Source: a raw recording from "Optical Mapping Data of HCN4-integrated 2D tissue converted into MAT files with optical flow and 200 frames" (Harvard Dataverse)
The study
The authors imaged cultured 2D cardiac tissue described as HCN4-integrated (HCN4 is a pacemaker channel) with a high-speed camera and computed optical flow, not shown here. The project README lists neonatal rat ventricular cardiomyocytes and calcium imaging, both inferred to apply.

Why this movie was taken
It is one of 25 recordings; no specific purpose is recorded, and it was not chosen for its content. File-name code 1 is undocumented (perhaps dish or camera position); most movies sharing a code appear to be repeats of one tissue. One grey panel: brighter means higher intracellular calcium (inferred), as normalised signal, black -0.4 to white 1.2. It shows change over time, not anatomy or single cells. A 3 x 3 pixel spatial filter is listed. Baseline was apparently removed by a temporal high-pass filter, so darkening after a bright phase and slow recovery can be artefacts; dark grey can be resting tissue or no tissue. The 300 frames each average two stored frames (201-800 of 4,000); 164 x 164 px enlarged 2x. Frame rate, scale, indicator, HCN4 cell location and any pacing or drug are unknown.

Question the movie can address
How does the calcium signal change across the field over time?

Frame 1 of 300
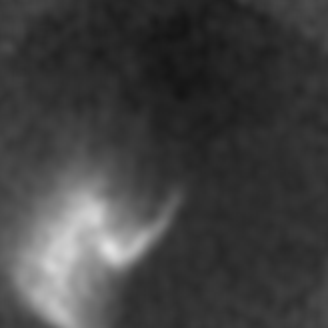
The system is a cultured sheet of cardiac muscle cells, probably neonatal rat ventricular myocytes, with HCN4 built in at unknown locations. In such sheets, a depolarised cell passes current to its neighbours through gap junctions. Each recruited cell opens L-type calcium channels, the entering calcium triggers release from the sarcoplasmic reticulum, and SERCA and sodium-calcium exchange then clear it. Each beat therefore crosses the tissue as a calcium wave, followed by refractory cells that cannot fire again at once. HCN4 carries an inward current that can drive spontaneous firing. The recording asks where calcium rises, and by what route it spreads.

At this moment only part of the sheet is active: calcium is high in a broad region at lower left, joined to a narrow, hooked arm reaching toward the centre, while most of the field is low. The arm's sharp outer edge and more gradual fading on its inner side suggest a front advancing outward toward lower right, with recovering cells behind. The bend could mean conduction around refractory or poorly coupled cells, or a re-entrant wave; one frame cannot decide, nor show a pacemaker site. The darkest upper-central area may have fired recently, though filter undershoot could contribute.

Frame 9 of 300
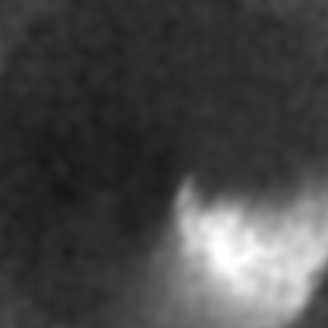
The active wave has swept from the lower left along the bottom of the sheet into the lower right, while its inner end has stayed close to the centre. This turn around a nearly fixed pivot favours re-entry, with each cell exciting its neighbour around a refractory or poorly coupled core. Less than a full circuit has been seen, so a wave merely bending around an obstacle remains possible.

Cells at lower left have returned to low calcium, consistent with SERCA and sodium-calcium exchange clearing it. Outer tissue was recruited quickly, especially between frames 6 and 8. The hooked arm did two things. Its lower part advanced and merged with the bright lobe by frame 4, while its upper tip, already faint, faded almost in place. From about frame 5 a second narrow streak rose beside the faded tip and climbed back toward the centre, more slowly than the outer front. The wave therefore appears to have gone down one side of a narrow line near the pivot, turned its lower end, and started up the other side. Few cells cross that line directly, so it is probably a line of conduction block. Calcium stops at a curved border in the lower right corner, probably the culture's edge, and the upper front now faces quiet tissue.

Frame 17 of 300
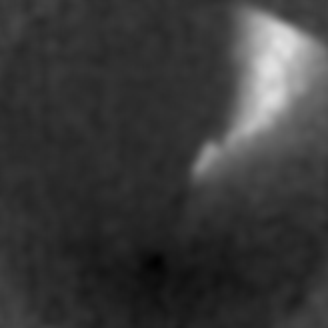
The wave has kept turning counterclockwise, climbing the right side into the upper right, so the active region has now gone about half a circuit from lower left. Its outer part crossed most of the sheet's height while the inner end shifted only slightly up and right of centre. This strengthens the case for re-entry, but the wave must still cross the left side and re-excite its starting tissue to prove it.

The front now faces quiet cells to its left, and their gap-junction partners are probably depolarising them next. Behind it, lower-right calcium fell steadily as cells cleared it, and the active band thinned. Near the pivot the band is narrowest and dimmer, with a small notch, which could reflect sharply curved, slow conduction through incompletely recovered or poorly coupled cells.

The jagged arm seen earlier merged into a smoother front by frame 12. Calcium also stops at an oblique upper-right border, probably more of the culture's edge. The dark spot below centre may be filter undershoot.

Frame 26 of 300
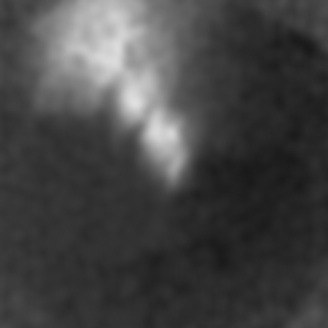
The wave has turned through the top of the sheet into the upper left, completing roughly three quarters of a circuit, while its inner end has drifted only slightly left near the centre. Re-entry is now the favoured explanation, but the lower-left cells where the movie began have not yet re-fired.

Conduction is uneven. The outer front crossed the top at about 5% of the field's width per frame, then from about frame 23 spread into the upper left at about twice that speed. There it was heading toward the lower left, along the same oblique axis as the fast sweep up through the lower right around frames 6-9. Speed that depends on direction fits cells aligned along that axis, because current meets fewer junctions along elongated cells than across them; alignment itself is not visible here, and local differences in recovery or coupling could contribute. Near the pivot, a narrow streak of raised calcium barely moved through frame 21, then widened by frame 26. This streak suggests that current from a few active cells struggles to excite many resting neighbours, or that block along a line delays it. The front has become stepped again, with separate bright patches offset from one another, which fits local delays in patchy tissue.

Upper-right cells have returned to low calcium. The darkest zone now trails the wave along the right side, as recovery plus filter undershoot would predict.

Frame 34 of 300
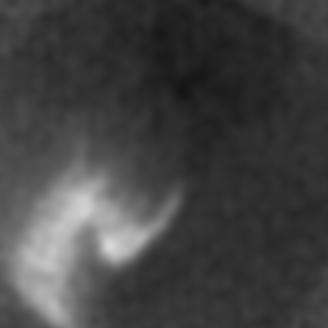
The wave has closed its circuit. It ran down the left side and re-excited the lower-left cells that were active at the start, about 33 frames earlier. This full turn establishes re-entry around a central pivot over this cycle: the returning wave found those cells recovered enough to fire again, so the beat needs no new pacemaker discharge. HCN4's contribution remains unknown.

The wave also regained its opening shape, a broad lower-left band with a thin, hooked arm. From frame 31 the arm's inner tip stayed nearly fixed while the lobe beside it moved outward, stretching the arm. This repetition suggests that lasting slow conduction or block beside the core shapes the hook, though incomplete recovery could also do so. Between lobe and band, a wedge of cells is still quiet, probably excited late through weaker coupling.

Upper-left calcium has fallen, and the darkest area is upper-central again, supporting my frame 1 guess that those cells had recently fired.

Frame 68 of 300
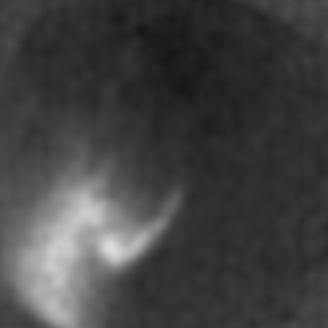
The sheet is sustaining re-entry: the wave made one more counterclockwise circuit, through bottom, right, top and left, and re-excited the lower-left cells about 34 frames later, nearly matching the first turn. No separate site of calcium rise appears in these frames, so each beat can be explained by returning current. Any HCN4 pacemaker cells inside the circuit would probably be reset by each passing wave before they could fire, although their role stays untested.

The hooked arm, its bright lobe and the late wedge reappear almost in place, and the wave again pivots about an oblique line near the centre, passing down one side and up the other. A repeat like this could come from lasting poor coupling or a gap in the tissue, or from functional block that each turn renews. Functional block is favoured: in another recording of what appears to be the same culture, these central cells fire full-sized calcium transients while the wave circles a different line, so they are not a permanent gap.

Quiet tissue ahead of the wave suggests recovered, excitable cells, but low calcium does not prove electrical recovery. Calcium also stops at a curved upper-left border, suggesting a rounded culture.

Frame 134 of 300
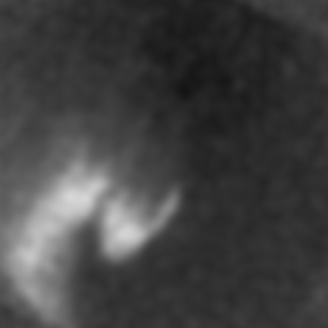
The sheet is still held in the same re-entrant circuit: over two more counterclockwise turns, the wave has come back to the lower-left cells about every 33.5 frames, so its rhythm has barely changed. The front is now slightly earlier in its cycle than at frame 68, with the lobe less advanced and the quiet wedge wider, as expected when 66 frames have passed and two turns take 67.

The wave pivots in the same small central area, and the stepped upper-left front, hooked arm and late wedge recur. Such stability alone cannot separate fixed patches of weak coupling from a functional line of block that each turn renews. Successive turns look alike: peak calcium alternates by only about 1% from beat to beat in most of the sheet, so there is no clear alternans, and the sarcoplasmic reticulum probably reloads similarly each time. A clearer gap now separates lobe from band, which could be local delay or simply the earlier phase. No independent focus appears, leaving HCN4's role unresolved.

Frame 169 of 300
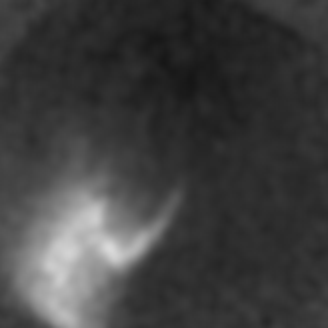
The sheet remains captured by the same re-entrant wave, which made one more counterclockwise turn through bottom, right, top and left. Thirty-five frames later it is slightly further along its path, as expected if the period is still about 33-34 frames. Its inner tip again stayed near the centre, and no separate focus appeared.

The later phase shows how the delayed wedge is recruited: the left-hand band has spread into it and joined the lobe, while cells behind the lobe have begun clearing calcium. The gap at frame 134 was therefore largely a matter of timing, a local delay rather than complete block. Current probably reaches those cells late through weak coupling, although incomplete recovery could also slow it.

Below centre, the spot with especially high calcium at frame 140 became the darkest by frame 151. This supports my frame 17 suggestion of filter undershoot after a large transient. HCN4's contribution remains unresolved.

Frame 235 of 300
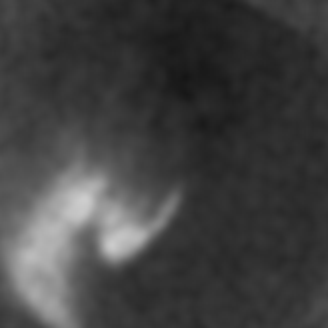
The sheet is still held by one stable re-entrant circuit. The calcium wave returned to the lower-left cells at frames 202 and 235, and the full turn seen between them again ran counterclockwise through bottom, right, top and left. At 33-frame steps (169, 202, 235) the front falls slightly further behind in phase, so the period is a little over 33 frames. The quiet wedge is open again, as at frame 134, which fits its being excited late rather than blocked.

The pivot is a line rather than a point. Within a turn the wave's inner end shifts by about a tenth of the field's width, but it comes back to almost the same place every turn. Thin streaks of slow activation meet there from upper right (frames 219-223) and lower left (now), along one oblique direction. Cells facing each other across this line, which spans roughly a third of the field, fire up to about half a turn apart, and those on it show only small calcium rises. This is what a line of conduction block would do, with the wave passing up one side and down the other; in HL1-6 cardiac monolayers, re-entry cores are also formed by such lines (PMC6004038). Optical blur across the line could also reduce its signal.

The spot below centre again rises to the display's ceiling, then darkens most deeply, so it is probably a fixed local property. No independent focus appears, and HCN4's role stays untested.

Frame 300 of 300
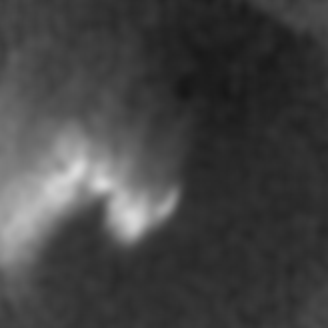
The sheet ends the recording as it began, held in one re-entrant circuit that has now made almost nine counterclockwise turns. The wave passed nearly the same stage at frame 267, ran through bottom, right, top and left, and at frame 300 is just short of that position. The period therefore remains a little over 33 frames, with no sign of the circuit speeding up, breaking up or stopping.

This turn shows how the quiet wedge forms. At frame 296 the upper-left front is a shallow arch; by frame 300 the left band and central lobe have outrun the cells between them, which probably receive too little current to keep pace. By frame 271 of the turn before, band and lobe had merged, so the delay is temporary.

The slow streaks beside the central line recur in the same places, so the line of block has not drifted. A steady position does not show that the block is structural, because a functional core can also stay put in stable tissue. The movie cannot show how re-entry began, or whether HCN4 helped.

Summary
This cultured cardiac sheet is held in one re-entrant circuit throughout. In such tissue, depolarised cells excite neighbours through gap junctions, each cell releases calcium and clears it, and re-entry persists if the returning wave finds recovered cells. Calcium was high at lower left in frame 1, at upper right by frame 17, and back at lower left by frame 34, a full counterclockwise turn. The circuit then repeated: cells just below the pivot show nine evenly spaced calcium rises, from about frame 5 to frame 273. The period is about 33.5 frames everywhere sampled, so the sheet completed almost nine turns by frame 300.

The wave turns around a line rather than a point. This oblique line, roughly a third of the field long, has low calcium signals, and cells facing each other across it fire up to half a turn apart, as expected for a line of conduction block. The hooked arm and late wedge recurred every turn (frames 1, 68, 169). Another recording of what appears to be the same culture, with the same outline and local signal pattern, shows a counterclockwise wave circling a different line of similar slant, with a shorter period of about 27.3 frames. This movie's core cells fire full-sized transients there. Functional block is therefore favoured over a fixed gap or scar. No independent focus was seen.

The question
The movie answers this clearly for pattern and rhythm. Calcium rises as one wave turning counterclockwise around a nearly fixed central line, with each region rising, clearing and then staying quiet until the wave returns. Frames 1-34 show the first circuit; frames 68, 169 and 300 show similar stages recurring, and the rhythm hardly changes. Away from the core, the wave moves about twice as fast along the lower-left to upper-right axis as across it, in both recordings.

It answers only partly why the wave behaves this way. Calcium lags voltage, so electrical block and recovery are not seen directly, and filter undershoot obscures true resting calcium. Without frame rate or scale, there is no beat rate or conduction velocity. Re-entry's origin and HCN4's role are not answered.

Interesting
1. The line of block is slanted along the axis of fast conduction in both recordings, though its position differs. Aligned cells could stretch a functional core in this way, while incomplete recovery and sharply curved fronts keep it from being crossed. The geometry is well supported; the cause is a guess. In HL1-6 cardiac monolayers, re-entry cores were lines of functional block that formed elsewhere after a restart (PMC6004038). Voltage mapping with staining for cell alignment, connexin-43 and fibroblasts would test it.

2. A spot below centre repeatedly has a very large transient, then the deepest darkening (frames 5-17, 140-151), and is also the brightest and darkest place in the other recording. It is therefore a lasting local property. Its true peak is unknown because it reaches the display's ceiling. It could mean greater calcium release, denser cells or uneven normalisation. Unfiltered ratiometric imaging and a caffeine test of calcium stores would help.

3. Each calcium rise lasts only about 4 frames at half height, and cells look quiet for most of the 33.5-frame turn. This suggests an excitable gap, and the shorter period around another line shows that this tissue can follow a faster rhythm. Confidence is moderate, because calcium does not report electrical recovery and conditions may have differed. Timed extra stimuli could reset or end the circuit; ivabradine, which blocks HCN channels, would test whether pacemaker current affects it, at doses low enough to spare the repolarising hERG current (PMC8537674).

